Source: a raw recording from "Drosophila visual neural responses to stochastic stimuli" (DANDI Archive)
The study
The authors image neurons of the motion-detection circuit in the optic lobe of living fruit flies during visual stimulation. They alter ion channel expression in single cell types to ask how the timing of inputs to the direction-selective T4 and T5 cells relates to the speed tuning of motion detection.

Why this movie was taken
It is one of many recordings, from a female control fly with no manipulation listed (Mi4_GC6f); others in the set have RNAi against the calcium channel cacophony in Mi4. Mi4 neurons, inhibitory medulla inputs to T4, express GCaMP6f (brighter when calcium rises). One two-photon fluorescence panel (930 nm excitation). The clip is an excerpt, 0 to 59.69 s, 195 frames about 0.31 s apart, each averaging 4 raw frames, so faster changes are blurred. Times assume 13 Hz imaging; the series header says 3 Hz, taken to be an error. Frames appear already motion-corrected, so jumps or black margins may remain; bleaching is uncorrected. Contrast is fixed, with 1 px smoothing. Scale, orientation and the stimulus during this clip are not recorded; horizontal stripes or uniform flicker are probably stray stimulus light. The clip was not chosen for its content and may be uneventful.

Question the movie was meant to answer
How does calcium in unmanipulated Mi4 neurons behave over time during a visual stimulation session?

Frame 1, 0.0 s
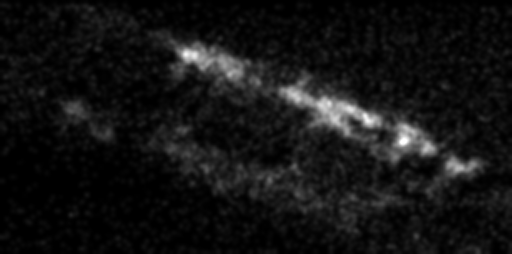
Mi4 cells are columnar medulla neurons, repeated across the visual map. Each spans the neuropil with arbors in distal layers and again in proximal layers, down to M10, where T4 dendrites lie. From other work, Mi4 is GABAergic and receives input from L5 and R8, among others. It signals by graded voltage, and its calcium rises slowly and persistently to brightening. T4 receives this delayed inhibition on one side of its faster Mi1 and Tm3 excitation, an arrangement thought to help suppress motion in the wrong direction. Voltage-gated channels such as cacophony could shape Mi4's timing. This control fly shows how calcium behaves with those channels undisturbed.

Here GCaMP6f outlines two roughly parallel strata of Mi4 arbors with a dim zone between them, where only thin neurites would be expected to cross. The brighter stratum breaks into clumps, in places split into two sublayers, probably the varicosities of neighbouring columns. The fainter stratum is patchier and more diffuse. These are probably the proximal and distal arbors, but without a recorded orientation I cannot say which is which. Brightness mixes arbor density, sensor expression, focus and calcium, so the brightest varicosity is not necessarily the most active. One frame cannot separate rest from response.

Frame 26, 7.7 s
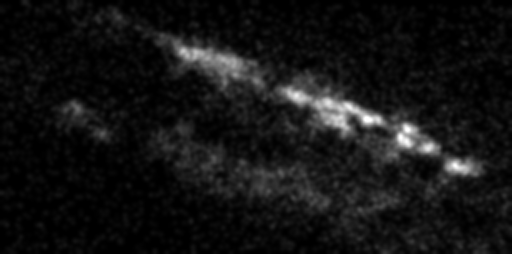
Mi4 calcium shows no sustained, population-wide rise or fall over these eight seconds. The bright stratum keeps its row of varicosities at an overall brightness steady to within about 5%, and the other stratum stays faint. GCaMP6f normally decays within about a second, so a large shared transient lasting seconds should have stood out. Brief or small responses in individual columns could still be lost in the averaging and noise. Because Mi4 signals by graded voltage, it may hold some tonic calcium at its release sites, but baseline fluorescence alone cannot show that.

The clear local change is in the isolated pair of patches in the fainter stratum. They nearly disappear at 2.5 s, stay dim, then about double in brightness near 6.8 s and remain bright to 7.7 s. The faint extension of the bright stratum opposite them also brightens, while the tip of the bright stratum nearest them dims. Neighbouring groups of Mi4 columns may thus be following different light histories. The loss at 2.5 s coincides with a large jump of the row, and one varicosity cluster goes from a single dominant spot to several, so movement through the focal plane contributes and could explain the local changes too. The stable row does support reading these clumps as fixed arbor anatomy.

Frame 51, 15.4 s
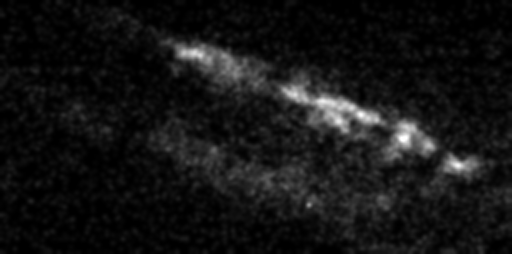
Mi4 calcium shows no change common to all columns, but one part of the population dips. The bright stratum keeps the same row of varicosities from 7.7 to 15.4 s. From about 9.5 to 11 s its half nearer the isolated patches dims by roughly 10%, and the tip closest to them by more, as does the facing part of the fainter stratum. The dominant varicosity does not dim, and the affected part is back near its earlier level by about 13 s. Arbors at both depths of the same columns changing together is what a calcium fall in those Mi4 cells would look like, though a slight tilt of that side out of focus would do the same.

The isolated pair of patches in the fainter stratum stays fairly bright through that dip, then dims by stages and is barely visible by about 13–15 s, while the rest of that stratum persists. This loss is slower than GCaMP6f's own decay. If it is physiological, calcium in those few arbors must be falling gradually, for example because Mi4, an ON cell, is seeing a dimmer patch of the visual field. Slow drift out of focus would look much the same.

The cluster that showed several spots at 7.7 s is dominated by one again by 8.9 s, well before the patches have faded. A single shared focal shift therefore does not easily explain both changes.

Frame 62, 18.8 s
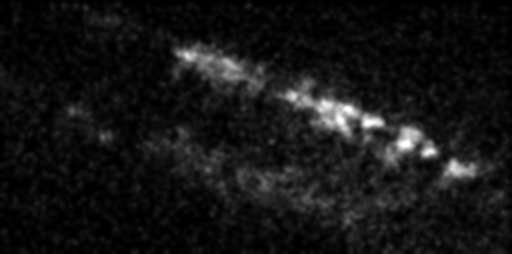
Mi4 calcium still shows no shared rise or fall, and the same varicosities persist along the bright stratum. The isolated pair of patches in the fainter stratum is visible again by 16.0 s, then fluctuates and appears as two small spots at 18.8 s. The dimming described at 15.4 s was therefore reversible, which argues against bleaching or steady one-way drift. These arbors could be following local light changes, but small back-and-forth movement through the focal plane would do the same.

In the bright stratum, neighbouring varicosities look more sharply separated at 18.8 s. The smaller one beside the dominant spot brightens, dims at 18.2 s and brightens again, with no lasting trend. Because outlines change along with brightness, movement or less blurring in the frame average probably contributes. GCaMP6f could follow changes over this time, but without the stimulus trace they cannot be assigned to visual responses.

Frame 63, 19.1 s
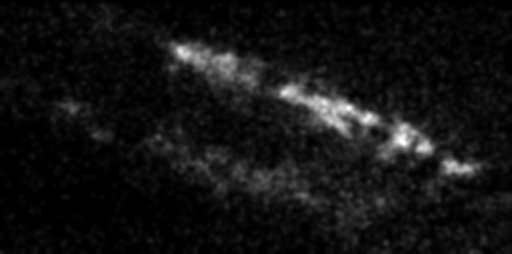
The Mi4 arbors move together within this 0.3 s step, so tissue movement, not calcium, probably explains most of the change. Varicosities along the bright stratum and the isolated pair of patches in the other stratum all shift slightly the same way, keeping their order and approximate spacing. Separate columns would not change calcium in a way that displaces both strata together. The fly's brain probably moved, perhaps with muscle activity or breathing, and motion correction left a small residue.

The varicosities that stood apart at 18.8 s now look softer and more joined, and several have lower peaks. Blurring across the averaged frames or a slightly different focal plane could do this. GCaMP6f could also dim partly in 0.3 s, so a small calcium fall is not excluded, but no shared response stands out. This strengthens the movement explanation for the earlier brief local flickers, although a sideways shift does not prove the slower dimming of the patches came from focus.

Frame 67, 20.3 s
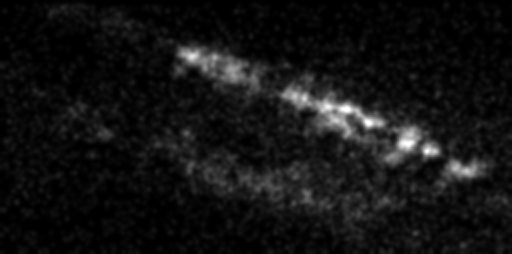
Mi4 calcium shows no shared change over this 1.2 s, and the Mi4 arbors again mostly report tissue movement. Along the bright stratum the varicosities look crisp and separate at 19.7 s, merge at 20.0 s, and separate again at 20.3 s as the whole row steps slightly along its length, keeping its order and spacing. The dominant varicosity and its smaller neighbour follow this pattern, bridged at 20.0 s and clearly apart at 20.3 s.

Calcium clearance could dim a varicosity within such a step, but it would not displace the row or repeatedly join and separate its parts. Small brain movements, blurred within each averaged frame, explain this better, and would also change which neurites lie in focus. The isolated patches are fainter at 20.3 s, but they were similarly weak at 19.4 s, so this is not a clear calcium fall. Small responses in single columns remain possible beneath this movement.

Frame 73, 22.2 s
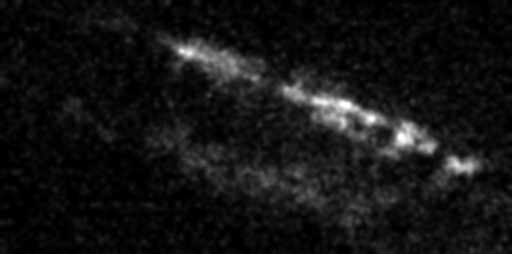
Mi4 calcium stays without a shared rise or fall over these 1.9 s, while the arbors keep jittering. The varicosities of the bright stratum soften at 20.9 s, are crisp and displaced along the row at 21.8 s, and shift back by 22.2 s, when the dominant varicosity and its smaller neighbour are bridged again. Their order and spacing hold throughout, as expected of fixed columnar arbors in a slightly moving brain.

The isolated patches in the fainter stratum do not follow this jitter. They drop by nearly a third at 21.5 s, before the row shifts, and stay low at 21.8 and 22.2 s although the row has moved out and back. Over the same second the tip of the bright stratum nearest them is somewhat brighter than at 19–20 s. Falling calcium in the patches' columns alongside a rise in the next columns would look like this. A slow tilt at that side of the tissue could do so as well, but the fast sideways jitter cannot be the whole cause. Any tonic calcium in Mi4 terminals remains unmeasurable from this steady baseline.

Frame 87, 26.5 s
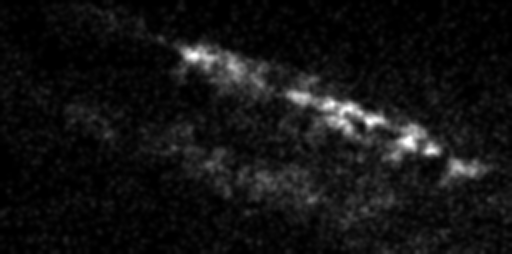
Mi4 calcium still shows no shared rise or fall over these 4.3 s, though GCaMP6f had ample time to report one. This does not mean that Mi4 cells are silent. Each column samples its own point in visual space, so if this clip includes the study's stochastic stimuli (not recorded), neighbouring columns could receive unrelated light changes and their small responses would largely cancel across the row.

The isolated patches in the fainter stratum behave like such a separate group. They fall to about half their 16–20 s brightness, stay there from about 23 to 25.8 s, and are clearly visible again at 26.5 s. This is their third low spell, after those near 3 and 14 s, so they are fading and recovering roughly every ten seconds. A repeating local stimulus could pace this, and so could slow movement of the brain.

The dominant varicosity softens around 24.3 s and is compact and bright again by 25.8 s. Nearby varicosities also blur and sharpen, however, so movement remains as likely as a local calcium change.

The bright stratum keeps the same two sublayers around a dark gap through all this jitter. The split is therefore probably real arbor anatomy, with the gap occupied by neurites of unlabelled cells.

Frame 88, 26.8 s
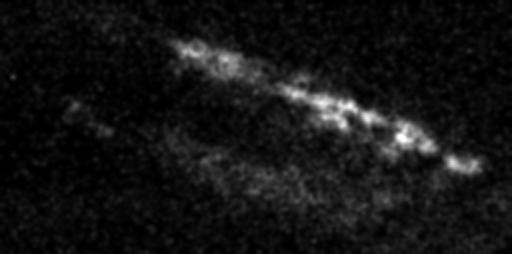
The Mi4 arbors shift again within this 0.3 s step, and calcium shows no shared change. The bright stratum moves slightly along its length with its order and spacing kept, the isolated patches move with it, and the dark gap between its two sublayers travels along, as fixed anatomy should.

Individual varicosities change unequally. The dominant one stays bright, while its smaller neighbour looks softer and becomes bridged to it, and the peak at the far end of the row breaks up. GCaMP6f could partly dim this fast in one column, but the altered outlines and simultaneous shift favour a slightly different slice, or less blurred view, of the same arbors.

The isolated patches look sharper and resolve into two spots, but their total brightness hardly changes. This is therefore a change of view, not a calcium rise in those columns. It gives no support to a simple seesaw in which one stratum comes into focus as the other leaves it.

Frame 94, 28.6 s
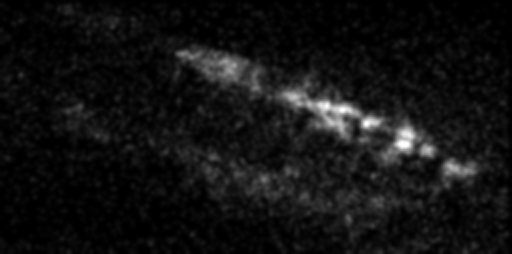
Most Mi4 arbors begin to dim slightly over these 1.8 s. By 28.6 s the smaller neighbour of the dominant varicosity, the swelling at the row's end and the fainter stratum are about 5–10% lower, although the dominant varicosity itself holds its brightness. A small calcium fall shared by many columns could start this way, but so could a slight loss of focus or excitation, and the change is close to the frame-to-frame noise.

The columns at the other side diverge. The patchy segment at the end opposite the dominant varicosity dims, most strongly at its tip, which loses about a quarter of its brightness. The isolated patches beyond it dip at 27.1 s, rise at 27.4 s and stay bright to 28.6 s. Opposite changes in neighbouring column groups fit different local light histories. Slow rocking that brings one group into the plane as the other leaves remains possible.

By 28.6 s the dominant varicosity resolves into two adjoining bright spots, with its smaller neighbour standing apart. It was a single peak at 28.3 s, so a slightly different or less blurred slice through the same arbor is likelier than new calcium activity.

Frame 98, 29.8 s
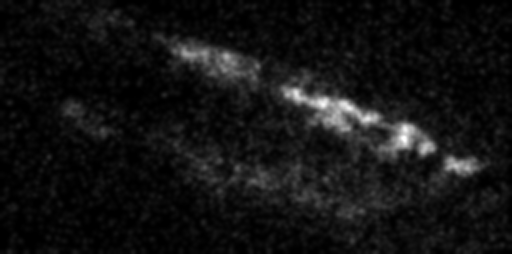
Mi4 fluorescence stays slightly reduced over these 1.2 s, at about 10% below its level before 26 s in most arbors, with no further shared step. The dominant varicosity is the exception and is still near its earlier brightness. The patchy segment at the opposite end recovers a little from its low near 28.5 s but remains below its earlier level, so its dimming was more than a brief flicker. The isolated patches stay bright throughout, which argues against a uniform loss of excitation, unless their own rise masks it.

Other local changes reverse within one or two frames. The varicosity just before the dominant one stands apart at 28.6 and 29.5 s but joins its neighbours at 28.9, 29.2 and 29.8 s. Calcium clearance could dim it, but would not repeatedly build and remove a bridge, so small movements of the arbors through the focal plane explain this better.

The two spots of the dominant varicosity merge at 29.2 s, yet a weaker upper part beside a brighter lower one is visible at 28.9 and 29.5 s. They are probably two neighbouring swellings, of one Mi4 arbor or of adjacent cells, that are not always resolved.

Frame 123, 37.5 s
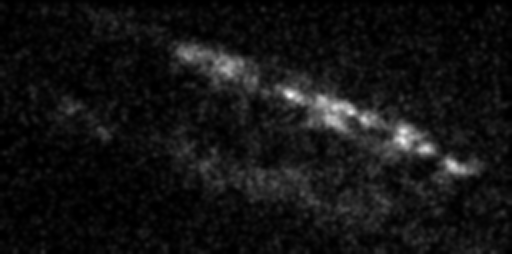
Mi4 fluorescence falls across nearly the whole population over these 7.7 s, reaching about 15% below its level before 26 s by 36–37.5 s. Varicosities all along the bright stratum decline, now including the dominant one, and the fainter stratum declines too. Mi4 calcium follows light with little decay (PMC7069908), so a dimmer background seen by many columns could lower it slowly like this. The order of varicosities, the dark gap and the contrast between arbors stay the same, which argues against a large change of focal plane. A slow drop in excitation or a small depth drift would also scale everything down, so calcium is only one explanation.

The isolated patches follow their own course. They fade by 31.1 s, are almost lost at 32.3 s, show weakly at 33.8 s, are lost again at 35.1 s and return as two spots by 36.3–37.5 s, just as the rest of the population is near its lowest. As they return, the tip of the bright stratum nearest them dims well beyond the shared fall. Their loss accompanies a smeared row at 32.3 s but a fairly crisp one at 35.1 s, so row sharpness does not set it. Their brightening again comes about ten seconds after the last, which favours a repeated local drive or a slow rhythmic movement over random drift.

The dominant varicosity is one compact peak at 31.1 s, softens at 33.8 s and resolves into two at 37.5 s, within its usual range.

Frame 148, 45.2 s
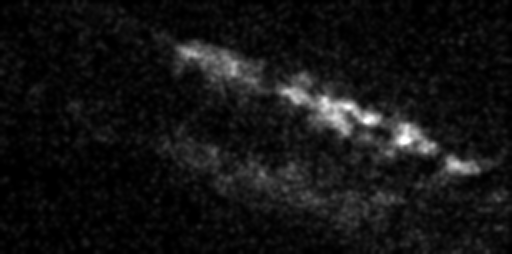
The Mi4 population recovers from its shared dimming over these 7.7 s. Most varicosities of the bright stratum and the fainter stratum stay low until about 38–39 s, then brighten together and are nearly back to their early level by 44–45 s. Recovery rules out bleaching as the cause of the fall. The dominant varicosity and the one just before it, compact and bright at 44.0 and 45.2 s, are part of this rise. Calcium rising again in many columns would explain it, for instance as the background brightens, but a slow change in excitation or depth that reverses would look the same, because the pattern of arbors hardly changes.

The isolated patches run ahead of this recovery and then against it. They peak near 40.0 s, when most varicosities are still dim, become a thin joined streak at 41.2 s, weaken by 42.8 s and are almost lost by 44.0–45.2 s as the population brightens. They therefore do not simply follow whatever scales the rest. The tip of the bright stratum nearest them does the reverse, with its lowest values near 40 s. As before 15 s, the fade is slower than GCaMP6f's own decay, so calcium in those columns could be declining gradually. The streak at 41.2 s hints at a slightly different slice, but it is brief.

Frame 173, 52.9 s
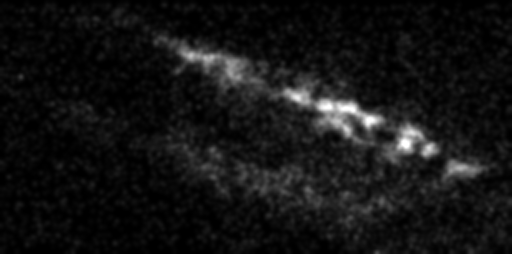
Mi4 calcium shows no shared rise or fall over these 7.7 s, now that the earlier dimming has reversed. The bright stratum is about as bright as in the opening seconds, so bleaching has not obviously eroded the signal. The row smears at 46.5 and 51.7 s and sharpens between and afterwards, as movement would cause. By 52.9 s the dominant varicosity again resolves into two, with its smaller neighbour apart, and a faint thread extends from the lower sublayer along the dark gap. This is probably a fine Mi4 neurite in the plane of focus rather than new growth or activity.

The isolated patches recover as two spots by 46.5 s, are bright from about 48 to 51 s, then join, weaken and are nearly lost by 52.9 s. The tip of the bright stratum nearest them does the opposite, staying dim while they are bright and about doubling from around 51 s as they fade. The facing part of the fainter stratum brightens with that tip, so the change runs through both depths of the same columns. This is what calcium alternating between two neighbouring column groups would look like, as when a stimulus lights one part of the visual field and then the next. Rocking of the tissue's edge through the focal plane could also swap them. The row is crisp at both 49.2 and 52.9 s, so its sharpness does not predict the patches.

The swelling at the row's end beyond the smaller neighbour also dims after 49.2 s, too briefly to call a trend.

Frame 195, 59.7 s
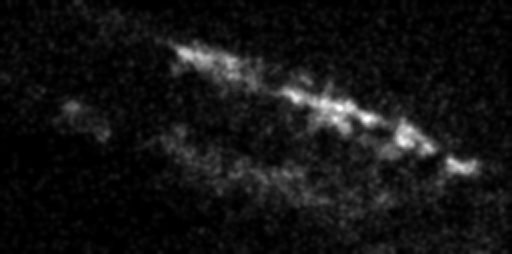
Mi4 calcium shows no shared rise or fall over these last seven seconds, and the population ends the clip at about the brightness it had at the start. The shared dimming between about 28 and 44 s was therefore fully reversed, and there is no sign of lasting bleaching.

The isolated patches return once more: almost absent until 55.1 s, faint at 56.3 s, two spots at 57.5 s, weaker at 58.2 s and clear again at 59.7 s, while the rest of their stratum barely changes. The tip of the bright stratum nearest them dims modestly as they brighten. This is their sixth recovery, after bright spells centred near 8, 18, 29, 40 and 49 s, so Mi4 arbors here have cycled about every ten seconds through the whole minute, roughly doubling each time. The two patches rise and fall together and their average outline is the same when bright and when dim, which makes calcium more likely than a changing slice. A stimulus repeating at this pace could drive a few columns, but slow rhythmic movement of the brain is not excluded without the stimulus record.

The swelling at the row's end is brighter again from 54.2 s, so its dimming at 52.9 s was brief. The fine thread along the dark gap is no longer distinct, as expected of a neurite leaving focus.

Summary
Mi4 cells repeat across the columns of the medulla. From other work, they are GABAergic, signal by graded voltage and give T4 delayed inhibition on one side of its faster excitation. Here GCaMP6f shows two strata of Mi4 arbors, probably proximal and distal. The brighter is a row of varicosities, partly split into two sublayers around a dark gap.

Mi4 fluorescence was steady to within several percent for the first 26 s. It then fell slowly across most arbors of both strata, to about 15% below that level at 36–39 s, and recovered by 44–46 s. The pattern of arbors did not change during this dip, so calcium, excitation or a small depth drift could each explain it. Fast changes came mostly from tissue movement: at 19.1 s both strata shifted together, and at 20.0–20.3 s varicosities merged and separated as their row stepped along its length.

One isolated pair of arbor patches in the fainter stratum cycled about every 10 s for the whole minute, roughly doubling in brightness each time (bright near 8, 18, 29, 40, 49 and 59 s). The tip of the bright stratum nearest them tended to change the opposite way.

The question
This movie answers the question partly. Unmanipulated Mi4 neurons showed no fast response shared by all columns, one slow and reversible population dip (lowest at 36–39 s), a steady ten-second cycle in a few arbors, and no lasting bleaching. It does not show how Mi4 responds to light, because the stimulus is unrecorded. Another control recording in this set shows population-wide rises of roughly 20–30% at about ten-second intervals, so a stimulus with that pace is plausible here, reaching only a few of the imaged columns. Frame averaging, noise and movement (19.1 s) could hide small or brief responses. Steady fluorescence in the other columns therefore means neither silence nor a measured tonic calcium level, and one control clip says nothing about cacophony's role.

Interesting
1. The isolated patches brighten and dim about every 10 s (lost at 44.0–45.2 s, bright at 48–51 s). The two patches move in step and keep their average outline, and the faint extension of the bright stratum facing them follows, as if whole Mi4 columns were responding. Calcium driven by a repeating local stimulus is the likeliest cause. Confidence is moderate, because a slight displacement along the row has a weak component at the same pace. Aligning the stimulus record and adding a calcium-insensitive red marker to Mi4 would test it.

2. The neighbouring tip of the bright stratum was dimmer in all six bright spells of the patches, weakly in some (opposite at 39–41 and 51–53 s). Adjacent columns may be seeing opposite phases of the stimulus, or tissue rocking may swap them in the focal plane. Confidence is low. Mapping each column's receptive field, and imaging several depths at once, would separate these.

3. Most arbors dimmed together by about 15% and recovered over some 16 s (lowest at 36–39 s). Mi4 calcium may follow slow changes in background light, because it decays little during light (PMC7069908). Confidence is low, since excitation or depth drift would look similar. Recording laser power, a red marker and background luminance would decide.

4. Part of the bright stratum keeps two sublayers around a dark gap through the jitter (19.1, 26.5 s). Mi4 may place its varicosities at two depths, perhaps serving different partners. I am fairly confident the split is anatomical, but its function is a guess. Sparse Mi4 labelling with layer and synapse markers, or comparison with a connectome, would test it.

